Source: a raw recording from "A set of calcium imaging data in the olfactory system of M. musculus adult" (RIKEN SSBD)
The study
Two-photon GCaMP imaging in living adult mice at several levels of the olfactory system (sensory neuron cell bodies, their axon terminals in glomeruli, mitral/tufted cell dendrites and cell bodies). The collection was made to compare activity during nasal airflow and during odors at several dilutions.

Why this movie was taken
It is one of several repeats of one field (posterior1, trial 4) imaged at different airflow rates; here the rate is 50, probably mL/min. It shows mitral/tufted cell dendrites in glomeruli; GCaMP (variant not recorded) brightens when calcium rises. Both panels show the same 509 x 509 µm field. Left: fluorescence in gray. Right: dF/F against the mean of 0-9 s; black no change, red to yellow to white increase, blue to cyan decrease. There are 104 frames, 0.429 s apart, 0.0 to 44.2 s of a 45 s recording. Airflow times are not recorded; onset near 13 s is only inferred from other trials of the series, and the end is unknown. Frames are a 3-frame running mean, blurred for dF/F, without motion or bleaching correction. Single sniffs cannot be resolved; fast flicker or banding may be aliasing.

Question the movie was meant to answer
Does calcium signal in the mitral/tufted dendrites change during nasal airflow at this rate, and if so where, when and in which direction?

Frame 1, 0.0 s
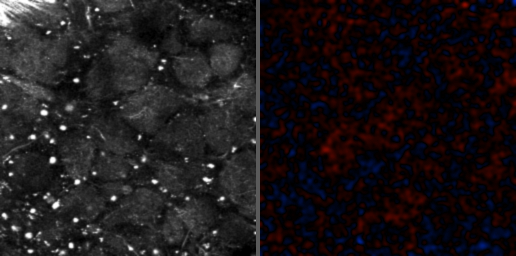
The mitral and tufted cells, output neurons of the olfactory bulb, each send an apical dendrite into one glomerulus, where it branches into a tuft. Those tufts fill the rounded, dim, textured territories packed across this field, most of them roughly 60 to 150 µm across; the darker seams between them probably hold periglomerular cell bodies, which lack the sensor. The compact bright spots and the fibrous streaks near one corner cannot be identified here; some may be autofluorescent or non-neuronal.

From other work, sensory axons expressing the same odorant receptor converge on a glomerulus and release glutamate onto these tufts, while local interneurons inhibit both axons and tufts. Depolarization and spikes admit calcium, which GCaMP reports. Many sensory neurons also respond to mechanical force, and airflow alone excites axons in about half of glomeruli, to differing degrees (reviewed in PMC13116878), while recruited inhibition could quiet others. This trial tests that balance.

For now the tufts are at rest, presumably before the imposed airflow. Their glomeruli glow evenly and dimly, and the dF/F is a weak mosaic of rises and falls. A slightly raised central patch beside a slightly lowered one approaches glomerular size, so it may be spontaneous or breathing-linked activity, but noise or slight tissue movement could equally explain it.

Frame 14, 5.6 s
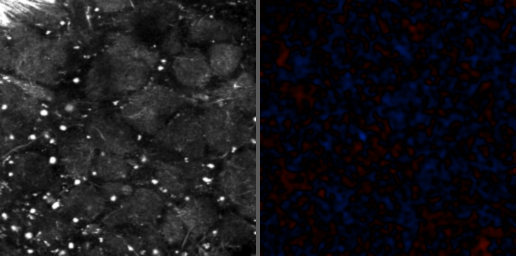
The mitral and tufted tufts stay near baseline, with brief, local calcium flickers but no sustained response in any glomerulus. The faint central rise at 0.0 s had dipped below baseline by 0.9 s, so it was not a lasting state. Weak patches approaching glomerular size appear around 2.6 s and are gone by 3.9 s. They could reflect breathing-linked or spontaneous input, but are barely above noise.

Finer structures fluctuate more clearly. A thin process in a central glomerulus brightens at about 0.9 s, fades over the next two seconds and ends slightly below baseline. This fits a brief calcium transient in one dendritic branch, perhaps from spontaneous spikes, though a slender process shifting through the focal plane would look similar. Curved streaks near glomerular borders at 3.9 s, one flanked by a decrease, look more like slight tissue movement; both have faded by 5.6 s.

These fluctuations set the floor that an airflow response must exceed in size, duration or glomerular shape.

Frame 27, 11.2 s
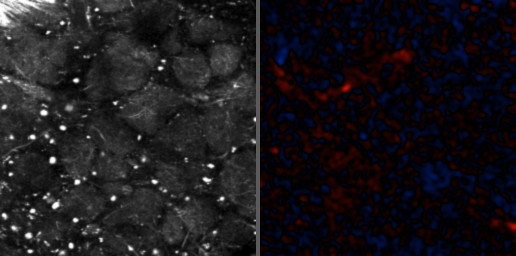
The tufts still show no field-wide response, and activity stays local, as expected if the imposed airflow has not begun (onset near 13 s is only inferred). The clearest candidate for real activity is in one large upper glomerulus, where a small patch along its upper margin rises by 8.6 s and stays raised through 11.2 s. This outlasts the earlier flickers and probably reflects calcium entering a few branches of one tuft, through spontaneous or breathing-linked input, rather than the whole glomerulus being driven.

A dim glomerulus in the lower half dips at 6.4 s, nears baseline by 8.6 s, then is low again from 9.4 to 11.2 s. Waning input or local inhibition could do this, but the dip is weak and slow drift remains possible.

By 11.2 s an arc brightens along the lower borders of two neighbouring glomeruli, with a decrease beside one end. Following a boundary rather than filling a glomerulus, it looks more like tissue shift than synaptic drive.

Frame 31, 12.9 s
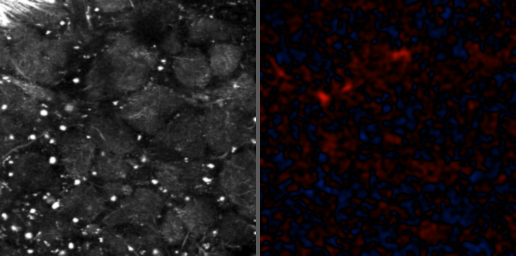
The tufts begin to show weak calcium rises spread across whole glomeruli, rather than confined to single branches. In the large upper glomerulus, the patch along its margin stays raised, and from 12.4 s a fainter rise spreads through much of the tuft. The lower glomerulus that had been dipping returns to baseline by about 12.0 s and is slightly above it by 12.4 to 12.9 s, so its earlier decrease was not a lasting suppression. A glomerulus near the bottom and the small ones at upper right also rise faintly.

Sensory axons probably release a little more glutamate onto several tufts at once. This could be the first airflow drive, since frame averaging smears an onset near 13 s slightly earlier, but breathing-linked input remains possible; the rises are barely above noise.

The border arc breaks into two persistent spots as its flanking decrease weakens, still more consistent with tissue shift than synaptic drive.

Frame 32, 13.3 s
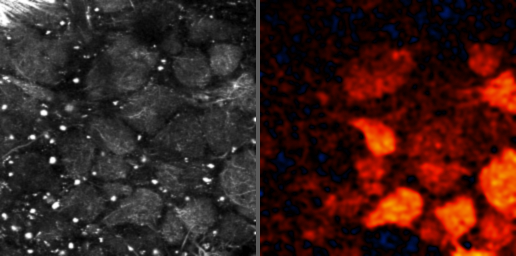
Airflow has probably begun to drive the bulb: within one frame, calcium rises steeply across the mitral and tufted tufts of a subset of glomeruli. The strongest responses are in the tapered central glomerulus, two near the bottom and two at the right edge, and their raw fluorescence brightens too. Each rise fills its glomerulus and stops at its border, which fits synchronous glutamate release from one receptor's converging axons and argues against tissue movement.

The drive is selective. The large upper glomerulus and several central ones rise more weakly, and those on the left barely change. Of the two adjacent small upper glomeruli, one rises while the other stays quiet, so sensory input or local inhibition probably differs between them. No glomerulus is clearly suppressed.

The strongest responders were near baseline at 12.9 s, so the faint rises then were probably not the start of this response. The border spots have nearly gone.

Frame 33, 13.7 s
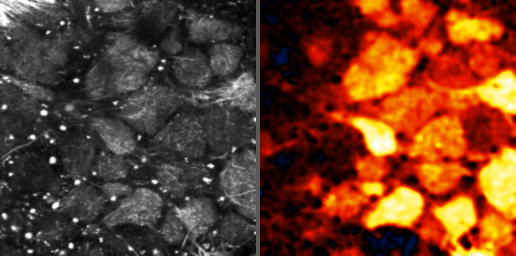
Airflow drive is now recruiting many more glomeruli. The early responders, including the tapered central glomerulus, the two near the bottom and those at the right edge, climb further. The large upper glomerulus and several central ones, which had risen only about 5 to 15% a frame ago, and one near the upper right, which had not risen at all, now reach about 50 to 80% across their whole tufts and brighten in raw fluorescence. Glomeruli therefore differ in timing as well as strength, perhaps because their sensory neurons differ in mechanical sensitivity or exposure to the flow.

The small upper glomerulus I called quiet has nearly caught up with its neighbour, so it was late rather than unresponsive. Most left-hand glomeruli and one beside the right-edge responders remain weak, although a small patch left of the large upper glomerulus has risen by about a quarter. A dark patch below a strong bottom glomerulus stays near or just below rest while everything around it brightens, but its dip does not deepen, so it gives no evidence for inhibition.

Processes leading to the right-edge and tapered glomeruli also rise, probably dendrites carrying spikes. Many compact bright spots show little relative change, consistent with autofluorescence.

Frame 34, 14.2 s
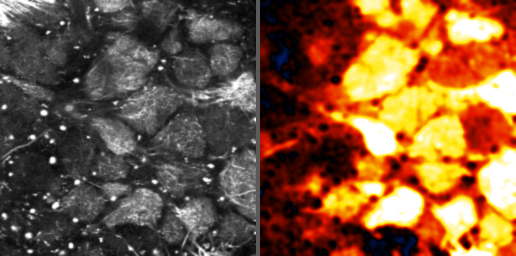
The mitral and tufted tufts keep accumulating calcium under the probable airflow drive, and the later-recruited glomeruli now respond strongly. The large upper glomerulus, the central ones and the one near the upper right climb sharply and brighten in raw fluorescence. The early responders now exceed the dF/F scale, so it cannot show whether they are levelling off. Frame averaging would turn even an abrupt onset into a ramp about this long, so continued growth need not mean growing axonal input.

Selectivity persists. The adjacent pair of small upper glomeruli and the one beside the right-edge responders rise only modestly, with sharp borders against strongly active neighbours. Their weak signal may reflect less sensitive receptors, stronger local inhibition, or out-of-focus light from those neighbours. Most left-hand glomeruli remain near baseline.

The curved process joining the right-edge glomerulus and a thin one at the left edge also rise further, probably dendrites carrying spikes. The dark patch below the bottom glomerulus stays slightly negative without deepening, leaving inhibition unproven.

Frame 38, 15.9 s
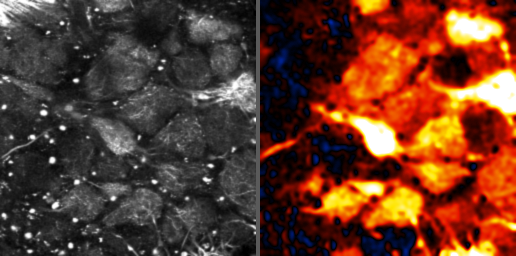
The mitral and tufted tufts pass their peak at about 14.6 s, and their calcium then falls at rates that differ between glomeruli. The large upper glomerulus and its central neighbour drop steeply after 15.0 s, as does the right-hand bottom one. Its neighbour farther right, an equally strong early responder, falls faster still and keeps only about 30% by 15.9 s. A small glomerulus below the tapered one peaks earlier, near 14.2 s, and is near baseline by 15.9 s. The tapered glomerulus, the fibrous right-edge one and most of the one near the upper right remain above the dF/F scale, which could hide some decline.

Early onset does not predict persistence: the lower right-edge glomerulus responded early yet fades substantially. Adapting sensory axons or growing local inhibition could cut the drive unevenly; if the airflow has ended or breathing modulates it, differences in calcium clearance could contribute.

In the small upper pair, one tuft returns almost to baseline while its neighbour stays modestly raised, so their responses diverge again. The dark bottom patch and parts of the left side are weakly negative, but inhibition remains unproven.

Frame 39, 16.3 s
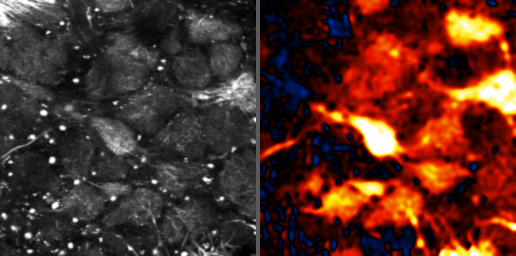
The mitral and tufted tufts keep losing calcium, and drive has probably dropped across much of the field at once. The lower right-edge glomerulus falls from a clear response to a faint one in a single frame. The large upper glomerulus, its central neighbour, the stippled glomerulus right of the tapered one and the strong right-hand bottom one also fade. The one near the upper right comes back within the dF/F scale, so it is now declining too.

Persistence remains glomerulus-specific. The tapered tuft still saturates, the fibrous right-edge one has slipped only in places, and the wedge-shaped glomerulus below the stippled one falls little. Sensory axons probably still release glutamate there, although slower calcium clearance could contribute.

A process at the edge of the fading right-hand bottom glomerulus stays bright, perhaps a dendrite still carrying spikes. Seams between fading glomeruli turn weakly negative, which could reflect lost background glow or baseline drift as easily as inhibition.

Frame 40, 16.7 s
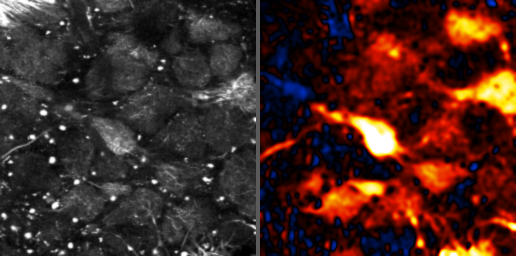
The mitral and tufted tufts continue to lose calcium, and the response is shrinking to a few persistent glomeruli. The stippled glomerulus falls to a faint, patchy rise, the right-hand bottom one fades further, and the large upper glomerulus's central neighbour nears baseline. Such steep falls suggest that their sensory input has largely waned or is being held down by inhibition.

The fibrous right-edge tuft now comes within the dF/F scale, so it too is declining, only later. The tapered tuft still saturates over most of its area, while the wedge-shaped one dims only slightly. Because all these cells carry the same sensor, slow GCaMP decay alone is unlikely to explain the contrast; continued glutamate release is more probable.

The large upper glomerulus fades unevenly: its lower part dims most while the upper part, including a small bright patch, stays raised. Different tufts within it may retain different drive, or two glomeruli may overlap there.

The clearest decrease so far lies outside the rounded tufts. A fibrous bundle on the left, which rose by about 20% with the main response, has crossed below rest and reaches about -13%. Its identity is unknown, so this could be a loss of calcium in active processes or a change in focus, and it is not evidence that a glomerulus is inhibited.

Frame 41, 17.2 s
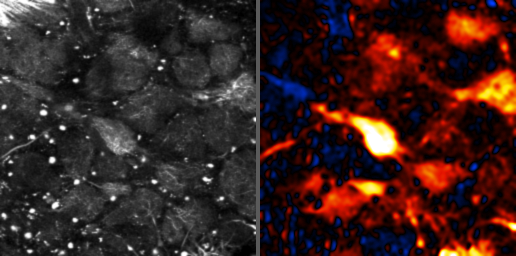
The mitral and tufted tufts keep losing calcium, but most now fall more slowly, as expected once drive has dropped and the remaining calcium clears. The stippled glomerulus keeps only about 14%, most clearly in a short streak at its margin, probably one branch, and the right-hand bottom glomerulus about 18%, beside its still-raised process. Neither falls below rest, so waning excitation explains the decline without requiring strong suppression, although GCaMP reports decreases poorly from a dim baseline.

The late-persisting tufts are joining in: the one near the upper right and the fibrous right-edge one dim throughout, and the wedge-shaped one slips a little. The saturated part of the tapered tuft shrinks by about a third in this frame, so it too is now declining.

The left-hand bottom glomerulus fades clearly, while the small fan-shaped tuft on its upper border stays strong. Such close neighbours probably belong to separate glomeruli with different input, rather than sharing one decaying signal.

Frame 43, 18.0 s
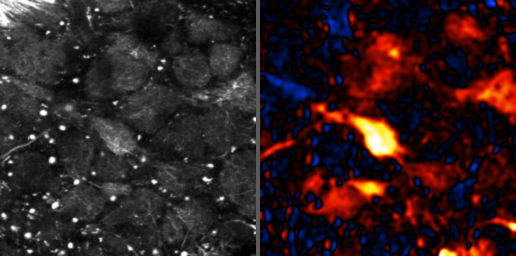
The mitral and tufted tufts no longer decline together: most late-persisting glomeruli are still losing calcium while others hold. The wedge-shaped tuft keeps falling by about 10% of baseline fluorescence per frame, the same steady pace as since 15.9 s, and reaches a faint rise by 18.0 s. The fibrous right-edge one and the one near the upper right dim throughout. Their sensory input has probably now waned too. The stippled glomerulus dissolves into a baseline mosaic without a coherent dip, so suppression of glomeruli is still not evident.

The tapered tuft now falls mostly within the dF/F scale, leaving only a small saturated core, though it remains the strongest of the central tufts. The fan-shaped bottom tuft also declines steadily, to about 80%, yet stays far above most others.

In contrast, the large upper glomerulus stops fading near 18%, and its lower part even rises slightly; the left-hand bottom glomerulus also holds near 25%. Weak continuing or breathing-linked glutamate release could sustain them. The thin left-edge process stays raised, suggesting that some dendrites still carry activity, although slow clearance or a focus shift is possible.

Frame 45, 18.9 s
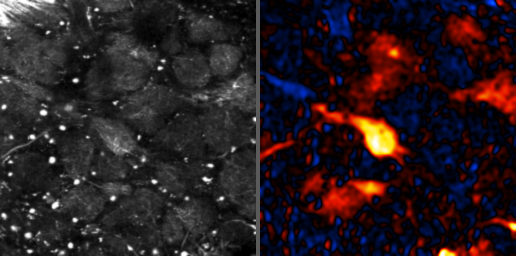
Several mitral and tufted tufts that had returned to rest now slip slightly below it, so the late phase includes weak decreases as well as fading excitation. Between 18.0 and 18.9 s the large upper glomerulus's central neighbour, the stippled glomerulus and the member of the small upper pair nearer the large one each turn more evenly negative, the last reaching about -5%. Because these dips increasingly fill glomeruli, they support suppression better than the earlier mosaic did. The small-pair dip returns at the same time in three repeats of this rate, so it is linked to the stimulus rather than chance drift. Local interneurons recruited by the airflow could be holding these tufts down; from other work, stronger excitation drives more suppression in some mitral/tufted glomeruli (PMC11908152). Reduced resting input or a focus change that accompanies each response could also produce so small an undershoot. The left fibrous bundle remains lower still, near -14%.

Excitation keeps contracting. The wedge-shaped tuft falls almost to baseline, the fibrous right-edge one dims further, and the tapered tuft's saturated core nearly vanishes. The large upper glomerulus fades again in its lower part, so the small rise at 18.0 s was not renewed lasting drive. The left-hand bottom glomerulus barely changes, probably retaining some input, while its fan-shaped neighbour drops by about a quarter.

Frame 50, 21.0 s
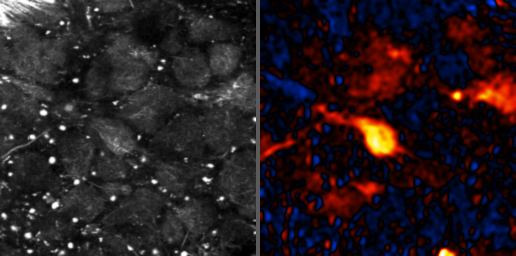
The mitral and tufted tufts no longer simply decay: a few glomeruli regain a little calcium while others keep losing it. The large upper glomerulus recovers broadly by 20.6 s, and the wedge-shaped tuft shows a faint rise from 19.7 s that weakens by 21.0 s. The fibrous right-edge tuft also strengthens slightly, so its persistence was not just a delayed decline. Weak renewed glutamate release, perhaps from continuing airflow or breathing, probably supplies these tufts.

The tapered tuft loses its saturated core but dims only slowly, suggesting sustained input, while the left-hand bottom glomerulus and its fan-shaped neighbour fade further. The large upper glomerulus's central neighbour stays below rest until about 20.2 s, then edges back, as expected if a modest inhibition were lifting, though drift remains possible. The small-pair tuft nearer the large glomerulus dips to about -7% near 19.7 s and stays below rest.

A compact spot beside the fibrous tuft brightens from about 19.7 s. It stays compact and in place, which fits a cell body or a thick dendrite admitting calcium, although a slight focus shift could also explain it.

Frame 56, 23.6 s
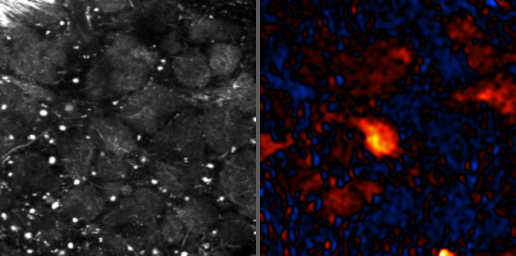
The mitral and tufted tufts move into a weaker late phase in which fading excitation in a few glomeruli coexists with shallow decreases in others. The tapered tuft falls from about 85% to 60% by 22.3 s and then nearly holds, while the fibrous right-edge tuft dims from about 38% to 17%, so their remaining drive is probably waning, though slow calcium clearance may also contribute.

The wedge-shaped tuft rises again, strongest around 21.9 to 22.3 s, and is near baseline by 23.6 s. The fan-shaped bottom tuft brightens briefly at the same moment before resuming its fall, so the drive may have reached both glomeruli together. Intermittent, perhaps breathing-linked, glutamate release could do this, although aliasing could set the apparent timing.

The large upper glomerulus's central neighbour dips again from 21.9 s, so its earlier recovery did not mark a lasting release from inhibition. The stippled glomerulus also turns more evenly negative from about 22.3 s, the quieter member of the small upper pair stays low, and the right-hand bottom glomerulus, an early strong responder, sinks to about -5%. Recruited interneurons could hold these tufts down, but reduced resting input or drift remains possible.

The compact spot beside the fibrous tuft fades smoothly, fitting a local calcium transient or a passing focus shift.

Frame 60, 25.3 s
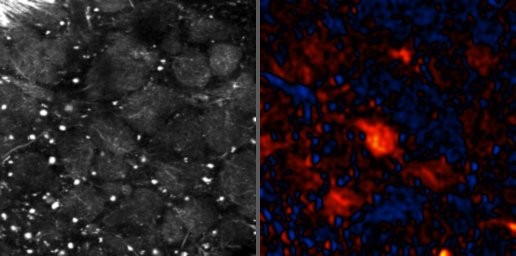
Several mitral and tufted tufts lose their remaining calcium together near 24 s, as others gain a little. The fibrous right-edge tuft drops within two frames and is at baseline by 24.5 s, as the large upper glomerulus loses its broad rise and keeps only its small bright patch, probably a few branches. Three repeats at this rate show the same fall of the fibrous tuft at the same time, about 10 s after the response began. A shared cue therefore probably removes its input, perhaps the end of the airflow, though that time is not recorded.

Meanwhile the wedge-shaped tuft rises a third time, from 24.5 s, with a brighter internal streak that could be a dendritic branch. Repeated rises filling this glomerulus strengthen the case for intermittent glutamate release, but their spacing of a few seconds may be aliased breathing. Faint rises also appear in a large left-hand glomerulus and in the one right of the stippled glomerulus, which stays below rest.

The right-hand bottom glomerulus, which responded early and strongly, now sits at about -6 to -7% across its whole tuft, up to its border. Uniform bleaching cannot give so local a dip, and a similar one recurs in the repeats; inhibition or reduced resting input could, without either being proven.

The tapered tuft still declines slowly. The left-edge process weakens.

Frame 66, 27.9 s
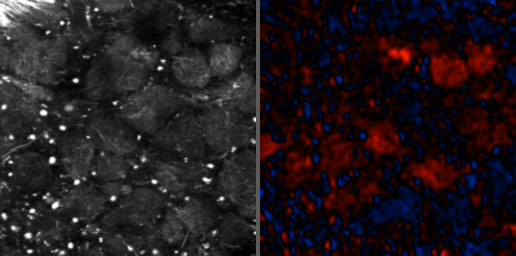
The mitral and tufted tufts continue their turnover as the last strong airflow-period response ends and the small upper pair becomes newly active. The tapered tuft falls from about 37% to 14% by 27.5 s, proportionally faster than its earlier slow decline, and the left-hand bottom glomerulus fades too. Glutamate release onto both has probably largely ceased, since calcium clearance alone should not speed up.

Both members of the small upper pair rise from about 26.2 s, and the one nearer the large glomerulus fills evenly to its border, at about 12%, by 27.9 s. It had sat at or below rest since about 17 s, so steady bleaching cannot explain that dip. The same swing from undershoot to rise returns in three repeats at this rate, so it belongs to the response to airflow; rebound as inhibition lifts, or newly arriving input, could produce it. The stippled glomerulus drifts back toward baseline, also consistent with lifting inhibition, while the right-hand bottom one stays a few percent below rest.

The wedge-shaped tuft stays raised throughout, so its input now lasts longer than in earlier episodes. The left fibrous bundle returns to baseline by about 26.2 s. Paired streaks on the left come and go, probably from tissue shift.

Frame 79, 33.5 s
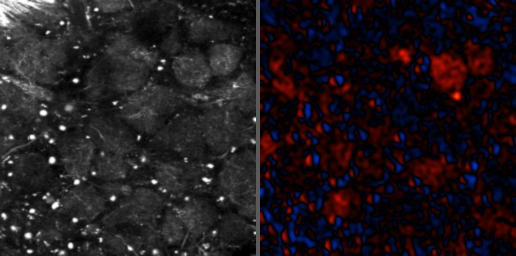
The mitral and tufted tufts now take turns: separate glomeruli gain and lose calcium over seconds while most of the field stays near rest. The tapered tuft rises again and is brightest at 29.6 s, then nears baseline by 30.9 s, so its fade at 27.5 s was not the end of its input as I suggested. The wedge-shaped tuft peaks at about 28.8 to 29.2 s and declines slowly, while the left-hand bottom glomerulus rises again from about 30.9 s. Their separate timing suggests local, glomerulus-specific glutamate release or shifting inhibition rather than one common drive.

The tuft in the small pair nearer the large glomerulus stays evenly raised throughout, while its neighbour fades and partly returns by 33.5 s. A compact spot on its lower border brightens from 31.8 s. It is the same spot that brightened beside the fibrous tuft at 20 to 21 s, and its return in the same place favours a cell body or dendrite carrying spikes over a passing focus shift.

The large upper glomerulus's bright patch vanishes, dips below rest around 29.6 to 30.9 s and returns by 32.6 s, consistent with intermittent activity in a few branches or slight movement. The left fibrous bundle, well below rest earlier, is now about 12% above it, so its signal swings both ways.

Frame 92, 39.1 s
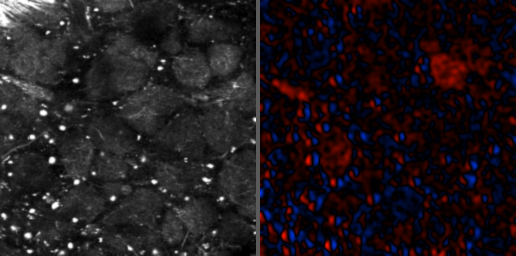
The mitral and tufted tufts keep taking turns, but several lose calcium together between 36.0 and 37.3 s. The wedge-shaped tuft, fading since about 29 s, strengthens again to a peak near 36.0 s, then collapses to baseline by 37.3 s. The large upper glomerulus's small patch disappears over the same interval. Glutamate release onto these tufts probably stopped, perhaps with added inhibition.

The right-hand bottom glomerulus, an early strong responder, falls to about -5% by 37.3 s and recovers only partly by 39.1 s; it had dipped as far at 24 to 26 s. Because this shallow dip roughly fills the glomerulus, local inhibition or reduced resting input is plausible; weak negative signal elsewhere makes a slight focus or baseline shift possible too.

The tuft in the small pair nearer the large glomerulus stays raised throughout, so its input is unusually sustained. A left-central glomerulus rises at 34.3 to 35.2 s, weakens and returns by 39.1 s, fitting intermittent drive. The late streak along the left fibrous bundle could be active processes or tissue movement.

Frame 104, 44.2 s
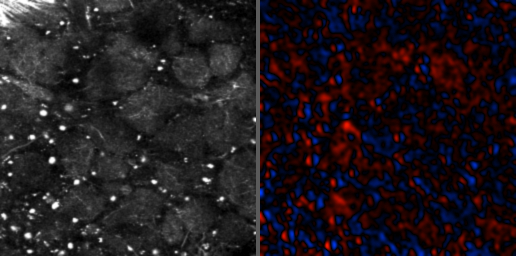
The mitral and tufted tufts finish in weak, local turnover, without a second field-wide response. The small-pair tuft nearer the large glomerulus holds its calcium until about 42.5 s, then fades to a patchy rise, so its unusually sustained input is probably waning. The left-central tuft weakens by 41.6 s and rises again at 44.2 s, strongest along its upper margin, while the large upper glomerulus regains its bright patch and a faint broader rise; intermittent glutamate release fits both.

The tapered tuft, the longest-lasting strong responder, dips to about -4% at 40.8 to 41.6 s, as weak inhibition or reduced resting input could produce. The large left-hand glomerulus also dips and recovers. Paired signals beside fixed spots come from a sideways displacement of just under 1 µm that set in during the main response and never reversed; it cannot by itself explain dips that come and go, but a change of focus could. A streak at the lower right edge peaks and fades, as it had around 25 to 27 s; its cause is unclear.

Overall, the trial shows a strong, selective, transient rise near 13 s. Small decreases also follow it, some of them recurring in repeat trials, but their cause, inhibition or otherwise, remains unproven.

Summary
Mitral and tufted cells each send an apical dendrite into one glomerulus, where sensory axons sharing a receptor excite it and interneurons can inhibit it. GCaMP reports the resulting calcium. Until about 12.9 s the tufts stayed near rest, with only weak local flickers. At 13.3 s calcium rose steeply in a subset of glomeruli, including the tapered central one and those at the bottom and right edge. Many more joined by 13.7 s, and the response peaked near 14.6 s, while most left-hand glomeruli stayed weak.

From 15.0 s the tufts lost calcium at different rates. Most had faded by about 18 s, but the tapered, fan-shaped bottom and fibrous right-edge tufts outlasted them; the fibrous one dropped abruptly to rest at about 24 s, and the tapered one faded to a faint rise by 27.5 s. A left fibrous bundle fell below rest from about 16 s and several glomeruli dipped by about 5% from 18.9 s. Afterwards single glomeruli rose and fell separately, including the wedge-shaped tuft and the small upper pair, until activity was again weak at 44.2 s.

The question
Yes, calcium changes, and the main direction is up. Rises fill whole glomeruli and also show in raw fluorescence, and the only sideways movement is under 1 µm, so tissue movement cannot explain them. They are strong in the central, bottom and right-hand glomeruli and weak on the left. They begin at 13.3 s, spread by 13.7 to 14.2 s and peak near 14.6 s; the 17.2 and 23.6 s frames show selective persistence. Three repeats at this rate show the same map and the same peak time, with onset within one frame.

Decreases are small, about 5 to 7% in glomeruli and 14% in the fibrous bundle. Several recur at the same time in the repeats, so noise or steady bleaching is not enough to explain them, but inhibition, loss of resting input and a focus change that accompanies each response are not separated. Airflow times are unrecorded and saturation hides some peaks. No trial without airflow was available, and this trial alone cannot show rate dependence.

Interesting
1. Response duration is specific to each glomerulus and not predicted by early onset: the tapered and lower right-edge tufts both responded early, but only the tapered one persisted. Receptors may adapt differently, or inhibition may differ. I am confident of the contrast, which repeats, not of its cause. With repeated odor, bulb output declines more than its input (PMC8474650), so imaging axon terminals and tufts together, with and without blocking inhibition, would separate these.

2. The small-pair tuft nearer the large glomerulus fell 5 to 8% below rest while other tufts were still excited, then rose above rest from about 26 to 42.5 s. The same sequence occurs in the three repeats, so I am confident it follows the airflow; rebound from inhibition or late input could cause it. The fibrous tuft's abrupt drop near 24 s repeats too and may mark the end of the airflow. By contrast, the wedge-shaped tuft's late rises (about 19.7 to 36 s) fall at other times or are absent in the repeats, and it also fluctuated by about 5% before 13 s, so they are probably spontaneous or breathing-linked. Recorded airflow and breathing, faster imaging and no-airflow controls would test both.

3. Weak responders cluster on the left. Their receptors may be less mechanosensitive, or their sensory neurons less exposed to flow; focus or expression could also differ. Confidence in the cause is low. Odor responses in the same glomeruli, and several focal depths, would help.

